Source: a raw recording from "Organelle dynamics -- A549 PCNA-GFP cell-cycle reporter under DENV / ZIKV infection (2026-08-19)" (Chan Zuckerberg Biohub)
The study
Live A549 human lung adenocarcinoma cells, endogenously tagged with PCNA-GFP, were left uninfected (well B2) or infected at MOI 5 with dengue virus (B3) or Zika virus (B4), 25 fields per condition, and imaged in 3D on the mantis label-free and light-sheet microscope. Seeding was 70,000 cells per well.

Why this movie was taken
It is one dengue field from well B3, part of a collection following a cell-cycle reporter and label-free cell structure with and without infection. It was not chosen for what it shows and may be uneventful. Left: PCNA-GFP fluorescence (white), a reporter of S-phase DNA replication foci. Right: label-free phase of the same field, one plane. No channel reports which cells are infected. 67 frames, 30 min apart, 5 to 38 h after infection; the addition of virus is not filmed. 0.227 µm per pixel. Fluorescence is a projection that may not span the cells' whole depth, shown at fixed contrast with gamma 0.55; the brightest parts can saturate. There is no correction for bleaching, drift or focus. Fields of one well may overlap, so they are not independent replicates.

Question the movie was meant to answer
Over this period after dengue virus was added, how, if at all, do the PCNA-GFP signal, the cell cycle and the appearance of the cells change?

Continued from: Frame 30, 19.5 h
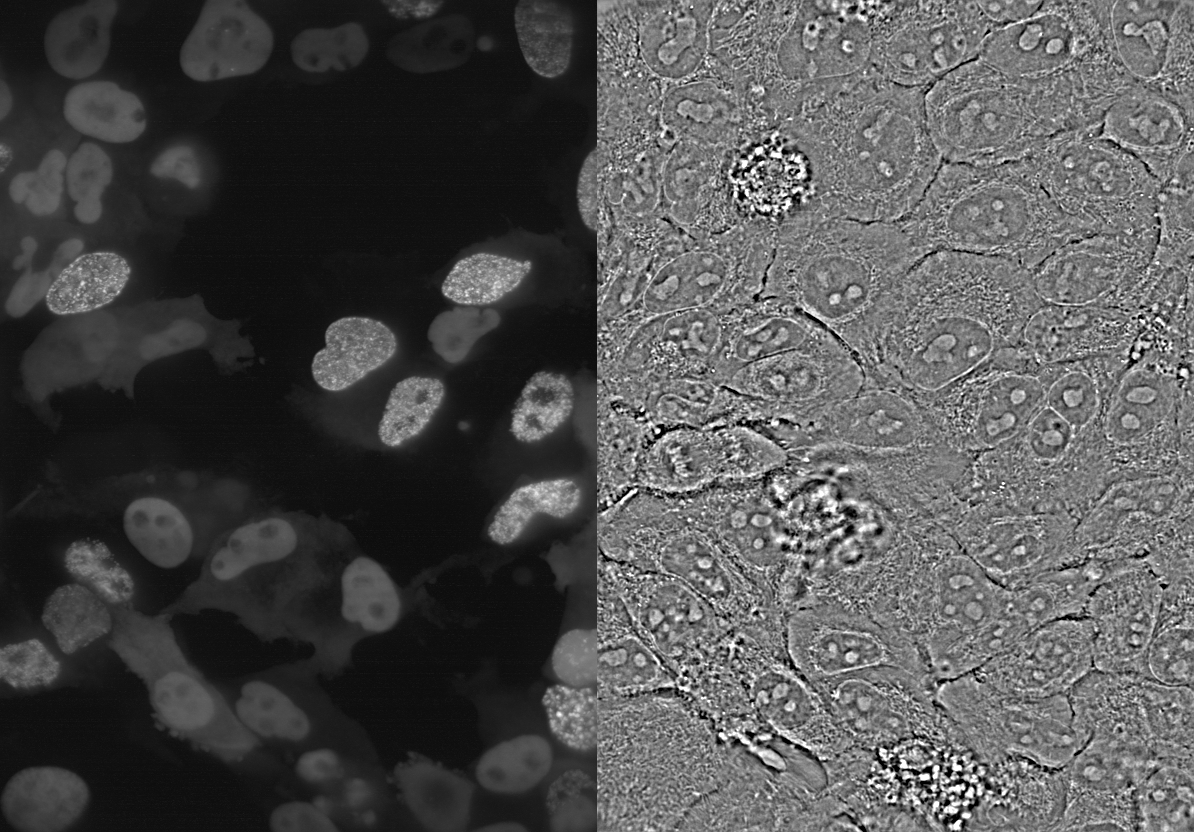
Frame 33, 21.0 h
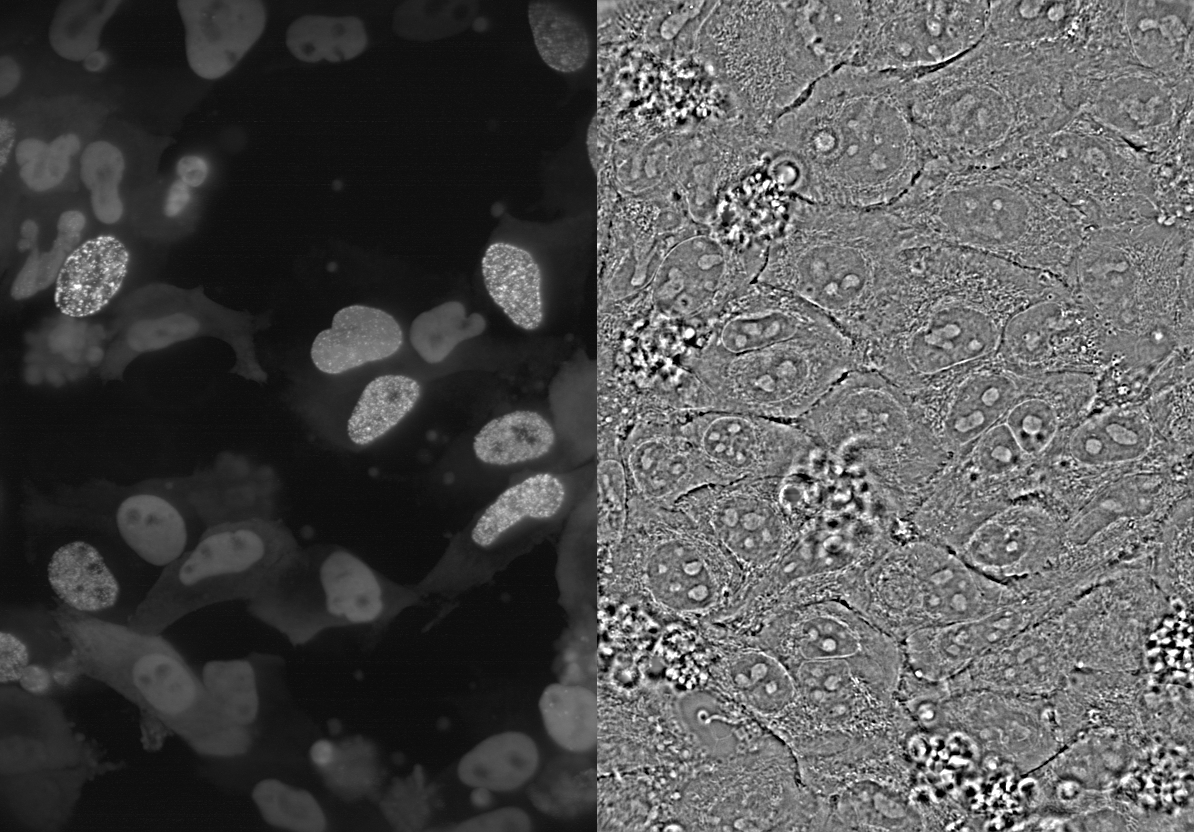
Cell death is now accelerating and is no longer confined to one cell-cycle state. At least five more cells become granular, blebbing bodies: one at upper left and one at lower left by 20 h, then others at the right edge, lower-left edge and bottom, and one in the left-hand cytoplasmic-PCNA group by 21 h. The upper-left and right-edge victims had smooth PCNA, while both lower-left ones were punctate, so two cells probably died during S phase. The cell dying at 19.5 h now holds two compact nuclear bodies, supporting apoptosis. The timing fits dengue cytotoxicity, though nothing marks infected cells.

Survivors keep cycling. The bottom-left nucleus, smooth since 18.5 h, gives way to a rounded body with dispersed PCNA at 20 h, while a bare gap opens beside it; by 20.5–21 h two spreading lobes meet at a cleft and refill the gap. This is probably mitosis, about 1.5 h after S phase. A right-edge nucleus gathers large PCNA clusters, then is nearly smooth at 21 h: a typical late-S finish. The heart-shaped central nucleus is different. It loses most of its foci between 19 and 20 h, about 11 h after they appeared, without any late clusters, so replication may have stopped early rather than finished. The upper-left speckled nucleus gathers brighter clusters. The PCNA-poor mitotic cell leaves two nuclei by 20.5 h.

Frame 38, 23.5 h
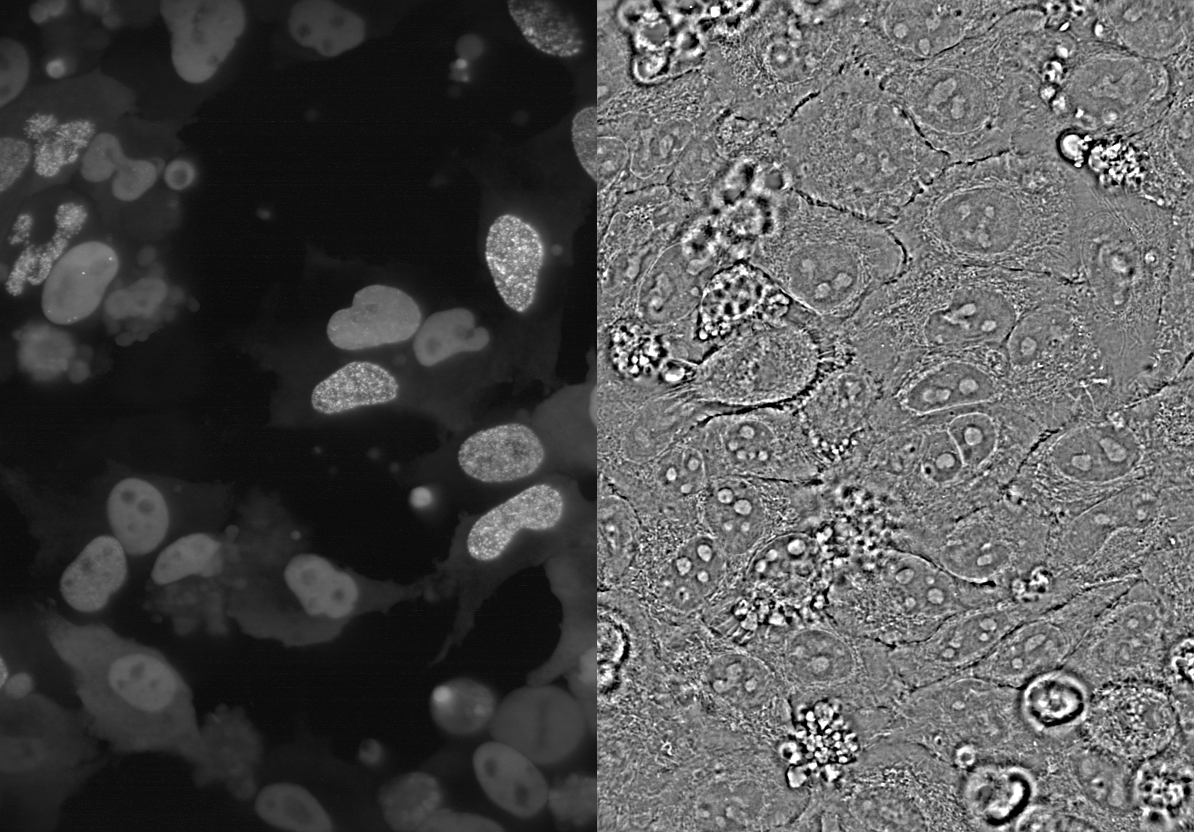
The cells are still replicating and dividing while more neighbours die. The upper-left speckled nucleus passes through a textbook late S phase: its PCNA gathers into large clusters by 22.5 h, falls to spots at 23 h and is smooth but for a few points by 23.5 h, so the last forks have finished. It had been punctate since 7.5 h, an S phase of about 16 h. Above and beside it, two lobed nuclei turn from smooth to punctate by 21.5 and 22 h. Their lobes change together, suggesting shared S-phase entry despite abnormal shape; the upper one descends from the cell that divided at 11.5 h, so its G1 took about 10 h. The heart-shaped nucleus is almost smooth, but it never formed late clusters, so completed replication is uncertain.

Near the lower right, the nucleus that left S phase at 21 h is intact at 23 h and becomes a round cell with a PCNA-poor stripe by 23.5 h: metaphase, after about 2.5 h of G2. A PCNA-poor cell also rounds with plate-like chromatin at 22 h.

Death remains abrupt: the spread left-hand cell with cytoplasmic PCNA blebs between 23 and 23.5 h, as does one near the lower centre. A bottom cell's nucleus shrinks before it blebs, and a PCNA-poor cell dies at upper right. Dengue cytotoxicity is plausible, but survivors show no uniform cycle arrest.

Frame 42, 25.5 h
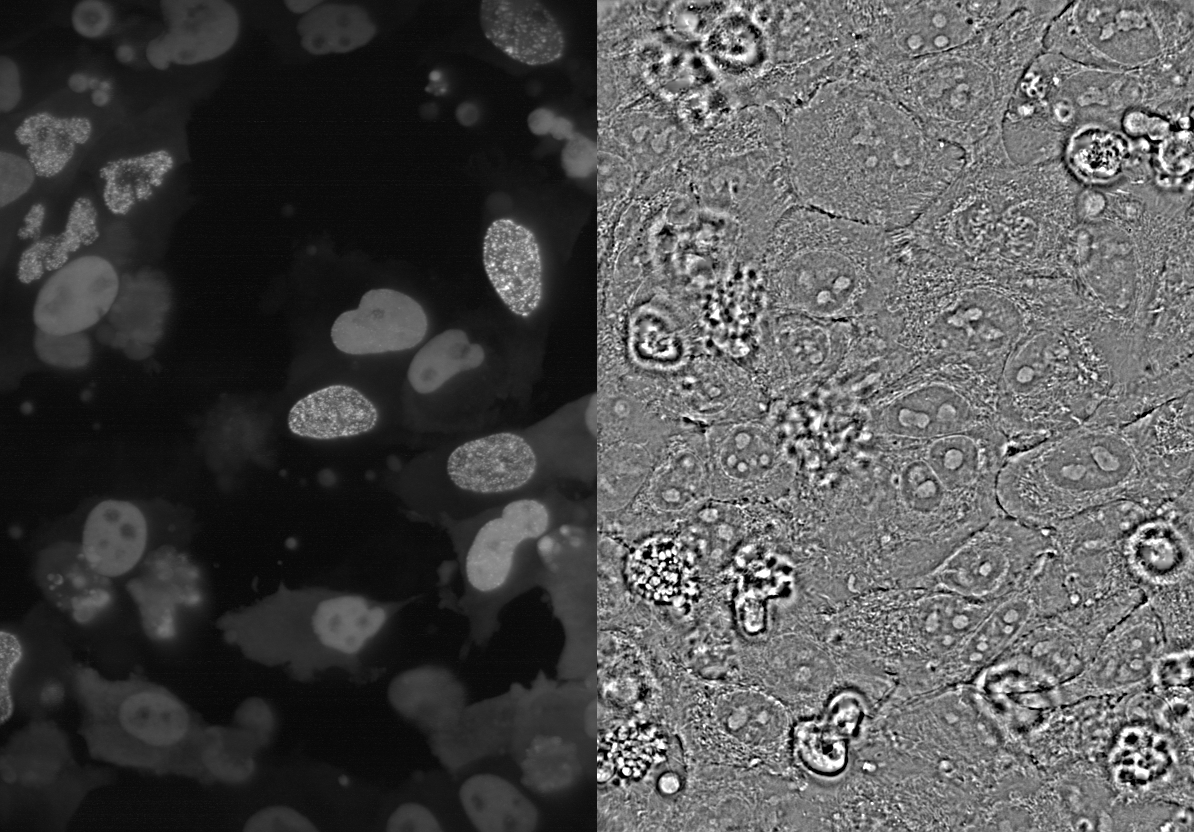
Cells keep dying one after another beside cells still completing the cycle. In the lower-left group, the right-hand cell collapses into a blebbing body by 24 h. Its left neighbour's nucleus is intact then, shrunken and irregular by 24.5 h and fragmented by 25 h, an apoptosis-like sequence. A right-edge nucleus, still punctate at 25 h, breaks into round bodies by 25.5 h, so this cell probably dies in S phase. Such clustering could reflect local spread of infection, shared lineage or a common stress; without an infection marker I can't choose.

Replication also stops and starts. The bean-shaped right-hand nucleus is evenly punctate until 24.5 h and almost smooth at 25 h, 11.5 h after its foci appeared. It skips the few large foci of late S (described in PMC3447815), so it may have dropped its clamps before finishing. The lobed upper-left nucleus turns punctate by 24 h, probably entering S phase.

The metaphase cell at lower right becomes two adjoining bodies with dispersed PCNA at 24 h, which spread by 24.5–25 h, so it divides. A PCNA-poor cell, rounded in phase at 23.5 h, is two adjacent bodies by 24 h, and another shows prophase-like condensed chromatin at 25.5 h.

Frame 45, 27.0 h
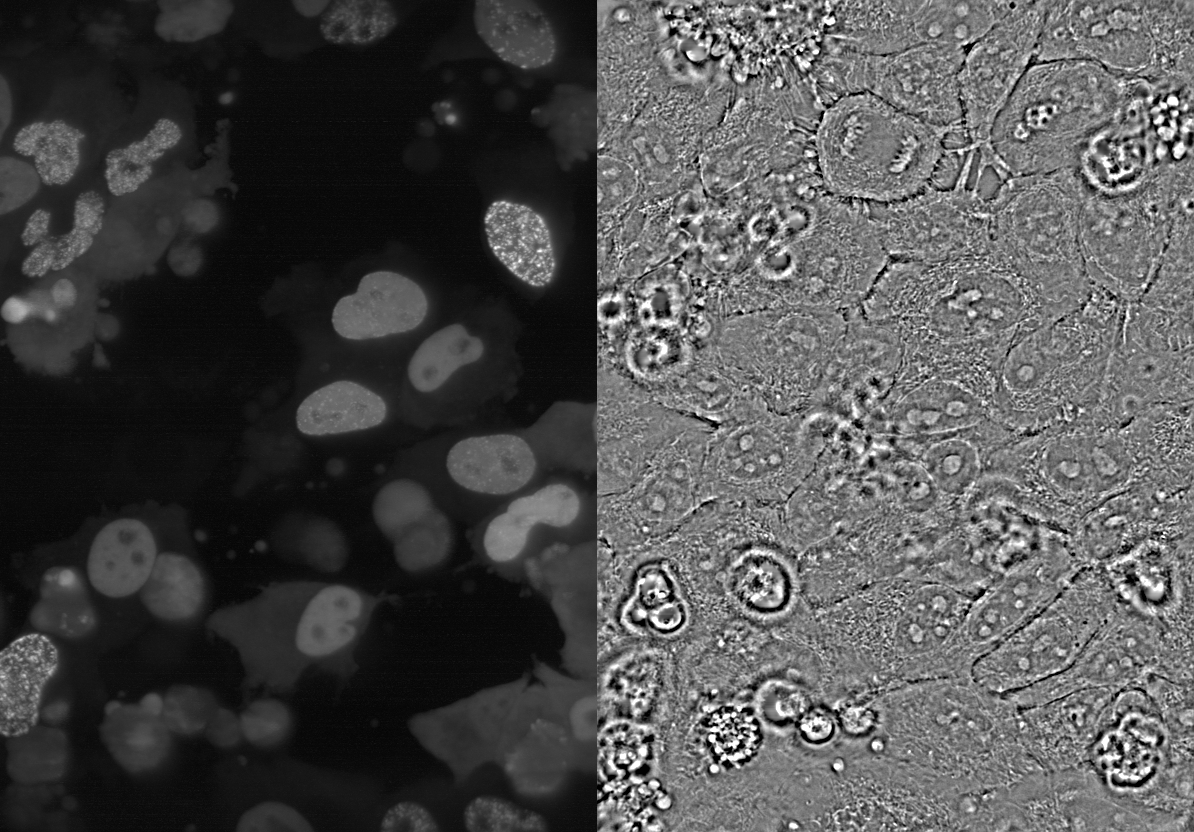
Survivors still divide, so they are not arrested. At upper left, the nucleus that finished a textbook late S phase at 23.5 h is intact at 25.5 h; by 26 h its cell holds dispersed PCNA with a PCNA-poor stripe, as at metaphase, and by 26.5–27 h two blebby bodies have replaced it. This is mitosis about 2.5 h after S phase; the bright compact bodies beside it are probably fragments of another, dying cell. A large PCNA-poor cell shows condensed chromatin at 26.5 h and two separated chromosome sets at 27 h: anaphase. The prophase-like cell seen earlier rounds at 26 h, but its outcome is unclear.

Replication behaves less regularly. The lower central nucleus keeps its fine PCNA foci until 26 h and has only scattered points by 26.5 h, about 10.5 h after they appeared; its right-hand neighbour follows by 27 h, after 8.5 h. Neither forms late clusters, and both times are short beside the 14–19 h in uninfected fields, so these nuclei may be unloading PCNA before replication is complete. At the top and bottom edges, three smooth nuclei become punctate by 26.5 h, probably entering S phase.

Death continues: the cytoplasmic-PCNA cell at lower left has a nucleus at 26 h and blebs by 26.5 h. Dengue remains plausible but unproven.

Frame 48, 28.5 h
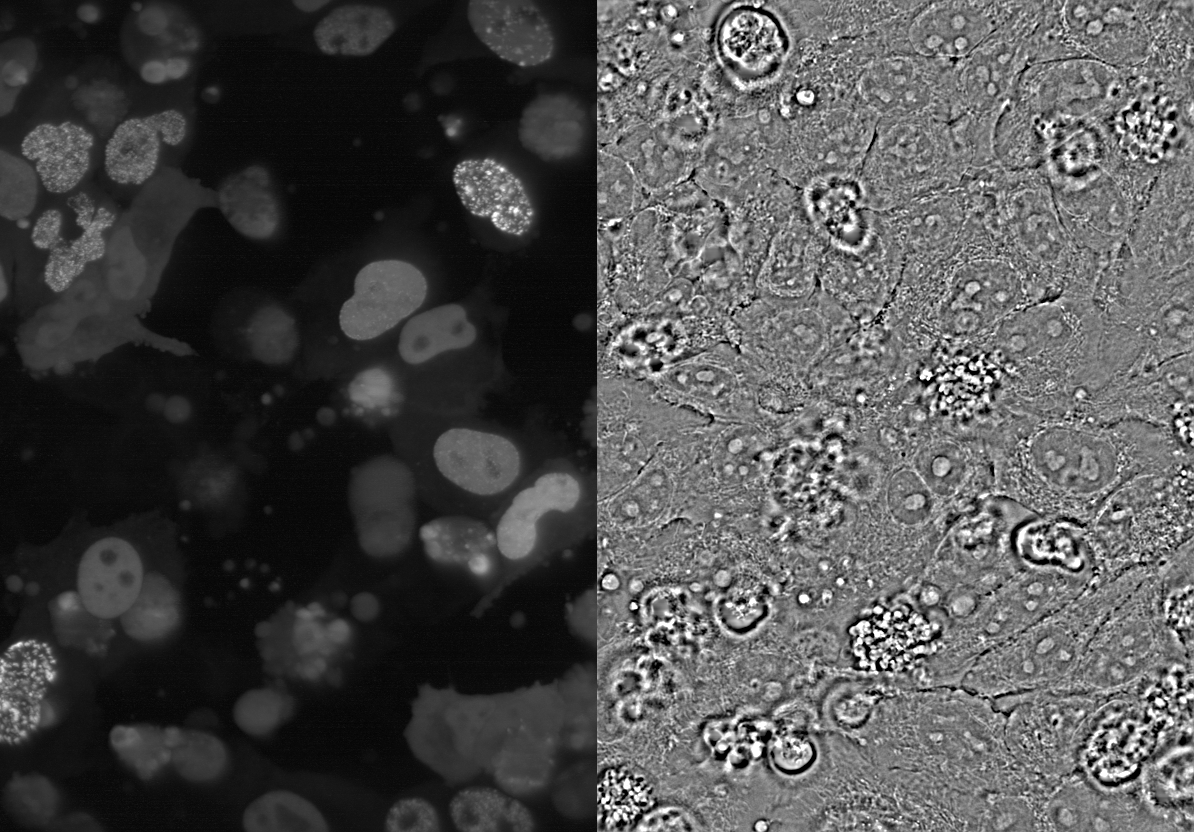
Death now catches a cell that had just lost its replication foci. The lower nucleus of the central group, down to scattered PCNA points at 27 h, shows them slightly more distinctly at 27.5 h. By 28 h it has shrunk inside a blebbing ring, and by 28.5 h it is a compact mass with fragments, an apoptosis-like course. It dies about 1.5 h after most of its clamps were released, never having formed late clusters; the remaining points could mark unfinished replication, or PCNA recruited to damaged DNA. The cell below it, with smooth nuclear and cytoplasmic PCNA until 27.5 h, retracts and blebs by 28 h, then fragments, so death is not specific to S phase.

Survivors still cycle. The upper-left daughters flatten by 27.5–28 h and show faint nuclei by 28.5 h, completing that division. The anaphase cell is replaced by two flat neighbours by 27.5 h, and another PCNA-poor cell with a metaphase-like plate then has lost its round outline by 28 h, probably dividing. The upper-right and lower-left replicating nuclei gather brighter, coarser foci, consistent with advancing S phase. Dengue cytotoxicity remains plausible, but infection is unmarked.

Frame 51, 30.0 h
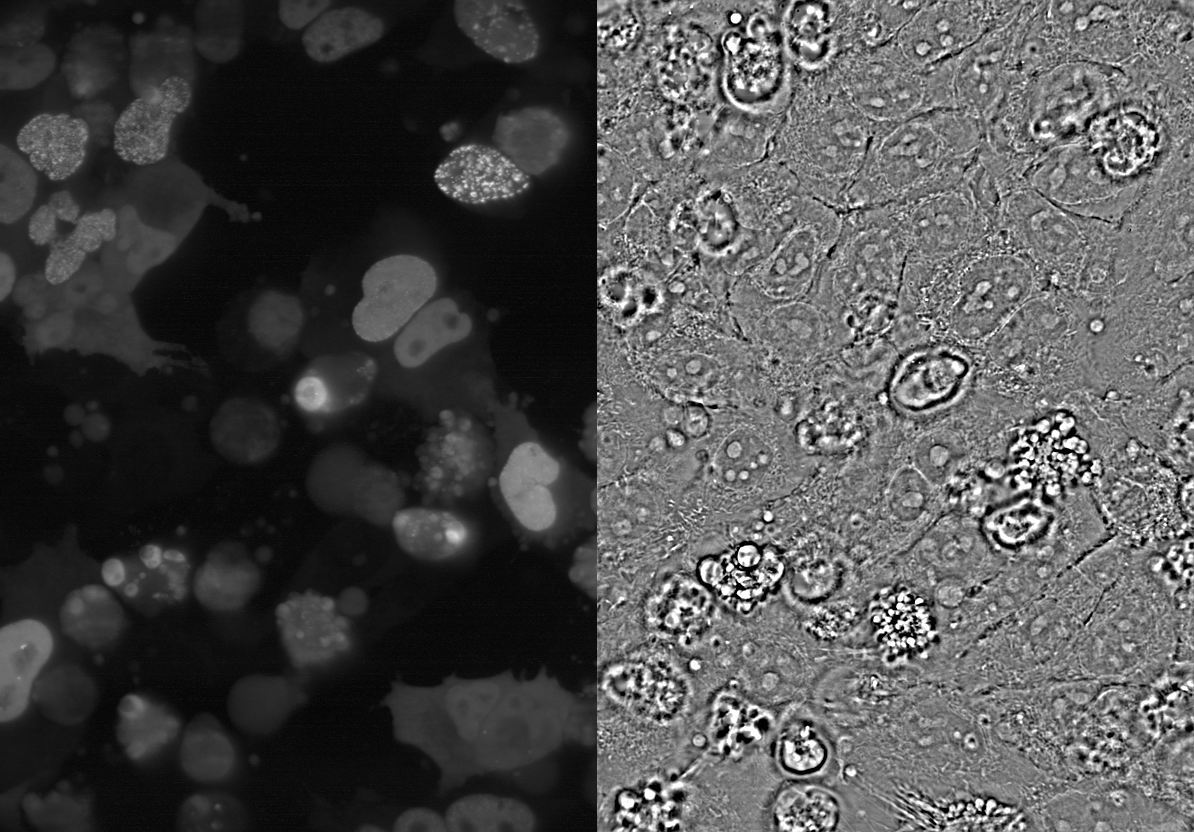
Apoptosis now takes two cells without replication foci, alongside a neighbour that finishes S phase. The lower-left nucleus, smooth and intact at 28.5 h, is shrunken and wrinkled inside a ring of blebs by 29 h, and by 30 h lies in separate round bodies. The smooth nucleus right of centre shrinks over the same half hour, then breaks into granules. This is the second nucleus that lost fine foci without late clusters, at 27 h, and it dies 2 h later, like its lower central neighbour; an interrupted S phase may precede these deaths. Caspase-driven chromatin collapse would look like this. The earlier dead central cell has lost its blebs and become a smooth oval with dispersed PCNA around one compact mass, perhaps swelling into secondary necrosis.

The left-edge nucleus gathers its PCNA into a few large clusters by 29.5 h and is nearly smooth at 30 h: its last forks finish and the clamps are released. The upper-left and upper-right nuclei remain punctate. I see no clear mitosis, but 1.5 h is too short to infer a block. Dengue cytotoxicity remains plausible but unproven.

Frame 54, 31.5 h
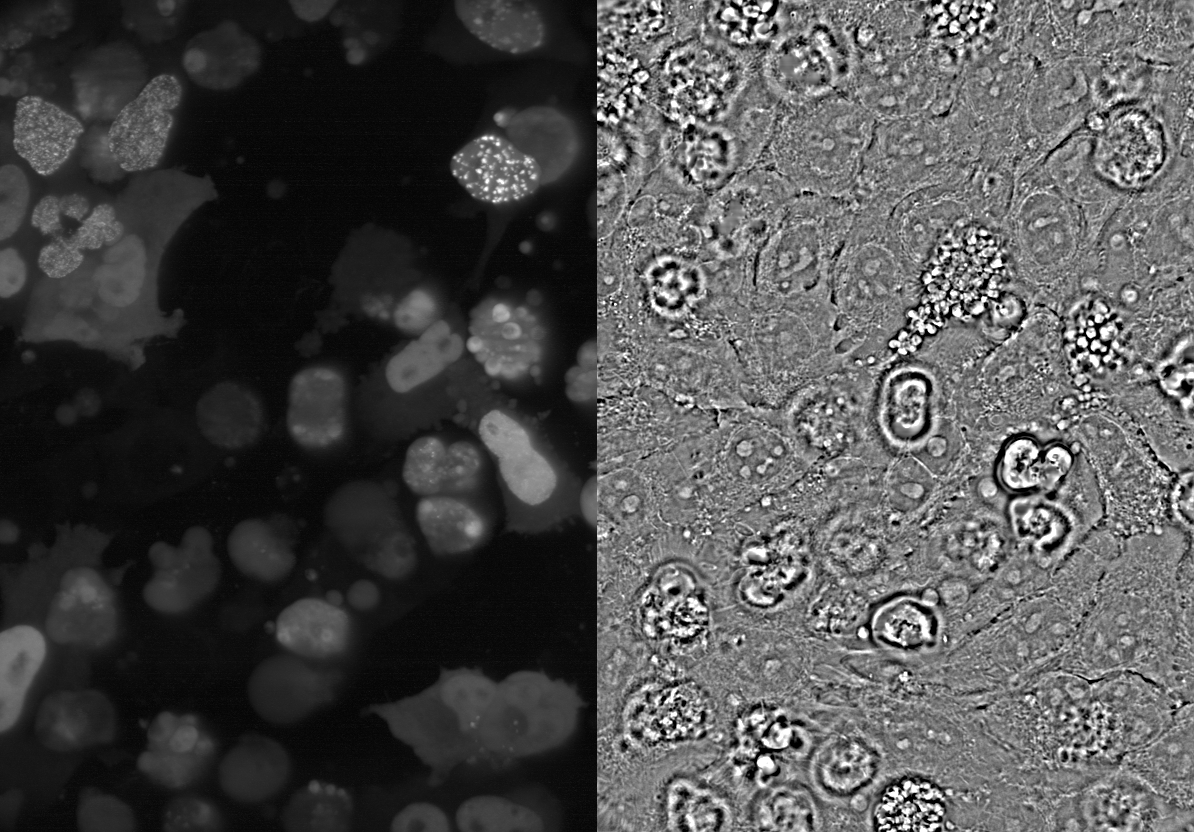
Apoptosis takes two more cells with smooth PCNA. The heart-shaped central nucleus is intact at 31 h; by 31.5 h it is a compact body with fragments beneath a large mass of blebs. It had lost most of its foci at 20 h without late clusters and then stayed undivided for about 11 h. G2 delay is one reading, but its replication may never have been completed, making it the third such nucleus to die. Long smooth intervals alone are not abnormal: an uninfected nucleus also stayed undivided for at least 7.5 h after S phase. Its smooth neighbour survives. A smooth top-edge nucleus is lost by 31 h as its cell blebs.

Older corpses change too: blebs right of centre enlarge by 31 h and merge into a smooth, two-lobed body by 31.5 h, while the central corpse's bright mass disperses by 30.5 h. Membrane failure and secondary necrosis are likely. The blebbing body near the right edge may be a detached corpse that drifted in.

The upper-right nucleus gathers fewer, brighter foci, so S phase still advances; the upper-left nuclei stay punctate. I see no clear mitosis. Dengue-induced death or delay remains unproven.

